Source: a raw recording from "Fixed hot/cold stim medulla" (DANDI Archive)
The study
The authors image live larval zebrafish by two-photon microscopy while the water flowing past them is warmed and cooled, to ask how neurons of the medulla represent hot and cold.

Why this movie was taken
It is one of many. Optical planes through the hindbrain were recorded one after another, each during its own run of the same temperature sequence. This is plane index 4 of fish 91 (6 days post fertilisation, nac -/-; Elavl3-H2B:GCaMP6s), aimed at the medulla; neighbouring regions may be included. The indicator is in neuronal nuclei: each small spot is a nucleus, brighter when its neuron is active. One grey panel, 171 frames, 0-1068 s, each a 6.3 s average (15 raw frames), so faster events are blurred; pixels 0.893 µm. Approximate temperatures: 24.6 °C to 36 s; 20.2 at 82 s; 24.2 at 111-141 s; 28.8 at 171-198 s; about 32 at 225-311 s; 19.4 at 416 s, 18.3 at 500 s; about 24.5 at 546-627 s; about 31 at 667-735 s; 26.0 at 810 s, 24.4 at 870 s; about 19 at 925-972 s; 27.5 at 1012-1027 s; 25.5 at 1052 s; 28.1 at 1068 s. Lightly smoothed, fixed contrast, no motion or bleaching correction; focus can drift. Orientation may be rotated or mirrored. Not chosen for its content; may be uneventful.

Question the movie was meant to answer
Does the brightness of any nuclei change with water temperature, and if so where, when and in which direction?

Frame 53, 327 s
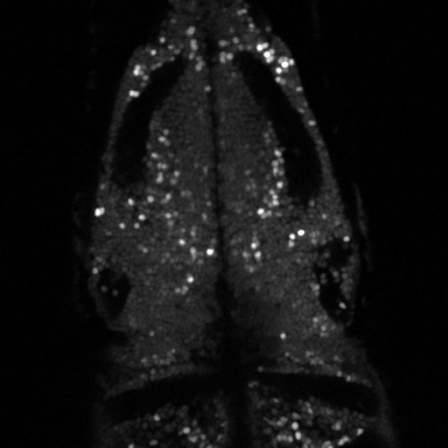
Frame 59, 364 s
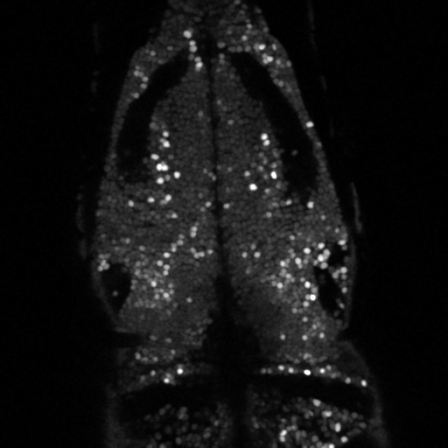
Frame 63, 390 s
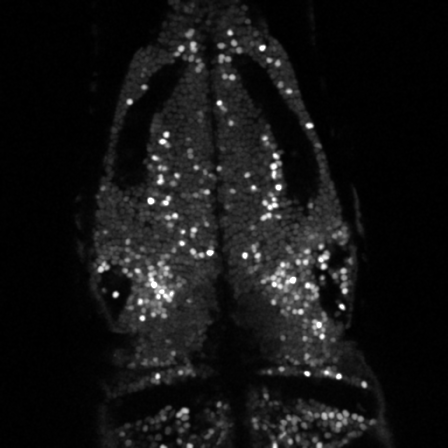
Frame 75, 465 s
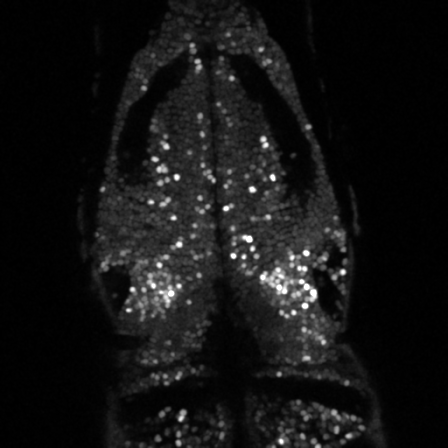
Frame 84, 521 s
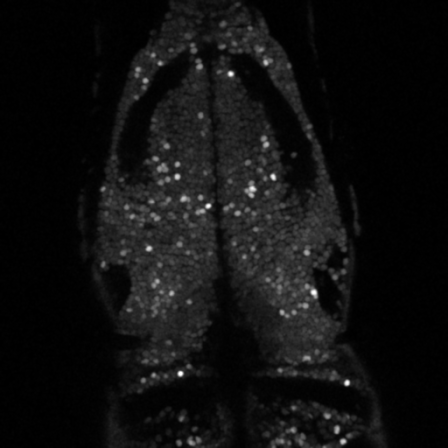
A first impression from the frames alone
One re-identifiable neuron looks suppressed by heat and active from neutral to cold. A nucleus at a constant position is bright at 25-75, 364, 452-484, 792-880 and 905-974 s, but not evident at 258, 327-333 or 729-760 s in heat or early cooling from heat. It reappears in both coolings from heat (between 333 and 364 s, and between 760 and 792 s). It stays bright at 823-873 s, when the water is near 24-26 °C, and dims by 986-1005 s on rewarming. Unlike the lateral groups it needs neither deep cold nor ongoing cooling, so it may carry an absolute-temperature or heat-inhibited signal. The notes mention a bright cell here but not this pattern. Depth also varies with heat, although 333/364 s and 760/792 s look similar in plane.

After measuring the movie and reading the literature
A fish brain cell dims when water warms
In one young zebrafish, one hindbrain cell glows brightly in cool and room-temperature water and, in the few hot moments when focus can be matched, looks about half as bright, but much of its apparent vanishing is tissue moving out of focus.

The tests that would settle this could not be run: a depth-corrected, unclipped recording of the cell, a behaviour record, and the same cell in another run or fish. The cell was re-identified in 0 of 3 other movies of this fish. Uniqueness and same-plane comparison, both needed by the reader's claim, came out against it.

The nucleus exists and its brightness at the listed times is largely as described. But temperature and settling move tissue through the imaging plane. Texture around the cell, with the cell masked, matches an in-plane reference between 0.15 and 0.95, and the trace follows it. The cell is equally dim at 0, 132 and 553-603 s in steady 24-25 °C water, and the dip at 415-433 s in cold is a focus loss. The pairs the reader trusted as one plane, 327/364 and 729/792 s, are not.

Focus does not readily explain everything. In 11 of 11 usable frames at or above 29 °C the cell is dimmer than each of its five best structure-matched neutral or cold frames, median log2 -1.35. Neutral frames forced to equally poor matches almost never fall to -0.9 and never to -1.35. Yet these 11 frames are not independent: eight are consecutive (722-766 s), two are at 327-333 s, one at 201 s, and the hot plateau supplies none. Smaller patches match some hot frames to off-plane neutral frames of 113-152 units, allowing only a modest fall. The residual tracks temperature (rho -0.61), weakening to -0.48 without both cooling legs.

The interpretation goes too far. A neighbouring nucleus behaves alike, and 9 of 33 testable nuclei in this plane meet the criterion under a biased selection. About 10 of 24 nearby nuclei fall in heat by more than 0.3 log2, so part of the fall may be general. Bright frames are clipped, so grading below 25 °C is unknowable. On fast warming the cell is already dim at 25.8 °C but bright there on slow cooling, against a simple absolute-temperature code unless depth or indicator lag is to blame.

Could processing have produced it? Display clipping flattens the bright state and could understate, not create, the fall. Averaging 15 frames blurs motion, and absence of motion correction in a single plane created much of the apparent on/off pattern; it could still account for the rest (about 22%).

The record has no results and no paper was found. Nearest opened work is mouse skin fibres whose cool-driven activity warming suppresses (PMC7272120). What is left as new is at most one fish hindbrain example. Seen: a probable fall in one cell. Untested: its cause.

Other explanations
A. Focus drift alone: about 22%. For: trace tracks structure match; cell vanishes at constant 24 °C; matches near focus are imperfect (0.74-0.80) and depth may be outside what neutral frames sampled. Against: 11 of 11 hot frames dimmer than all five matches and placebo rarely or never as low.
B. Indicator or optics dimmer in heat: about 6% as sole cause. For: about 10 of 24 neighbours fall by more than 0.3 log2, and the median of 33 bright nuclei is -0.47 (the latter selection favours falls). Against: 12 of 24 neighbours lie within 0.3 of zero and 2 rise.
C. Absolute temperature rather than rate. For: bright at steady 24.6 °C and in steady cold; rho with rate only -0.17. Against: clipping hides any grading from 18 to 25 °C; on fast warming already dim at 25.8 °C (1005 s, F 47, residual -1.5) though 175-217 at 25.7-26.4 °C on slow cooling. Hysteresis, indicator lag or depth error could each explain this; not separated.
D. Swimming, arousal or flow changes: no record available, cannot be tested here.
E. One unique neuron: came out against the reader. A nucleus near (273,175) behaves alike (log2 -0.97, r -0.62) and 9 of 33 testable nuclei in this plane meet the criterion.

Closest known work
PMC7272120 (opened, passages only): nearest. Mouse skin C-fibres with ongoing activity at 27 °C fire more on cooling and less on warming; warm suppresses them. Same: active at neutral, suppressed by warmth. Differs: mammalian primary afferents, spikes, fast stimuli. Left as new: at most an instance in a larval zebrafish hindbrain nucleus.
PMC9946826 (opened, passages only): mouse cortex neurons tuned to cool and warm, transient or sustained; warm follows absolute temperature, cool follows size of change. Differs: cortex, mouse, excitatory responses.
PMC2478666 (not opened, abstract only): rat hypothalamic neurons classed by slope of firing against temperature.
Larval-zebrafish heat-OFF types are recalled from memory only, not found and not tested.

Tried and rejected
One-dimensional depth embedding over planes 2, 4, 6: orders planes and shows heat moving planes 2 and 4 towards plane 6, but collapses near focus, so not used for matching. Finding the cell in planes 2, 6, 8: plane 2 approaches only in heat (at most 0.66; F about 34-102 in the best-matching frames); planes 6 and 8 never above 0.28. Plane 2 hot frames against plane 4 neutral frames: matches 0.5-0.73, F 28-102; mostly below their matches but some are not (245 s, F 102, about equal to matches of 113-154; 258 s, F 76 against 49-113), so inconclusive. Mirror partner: not measured. Class count over four movies: biased by choosing nuclei bright at 873 s; existence only. Not possible here: unclipped raw data, depth-corrected volumes, behaviour record, other fish at a matched plane.

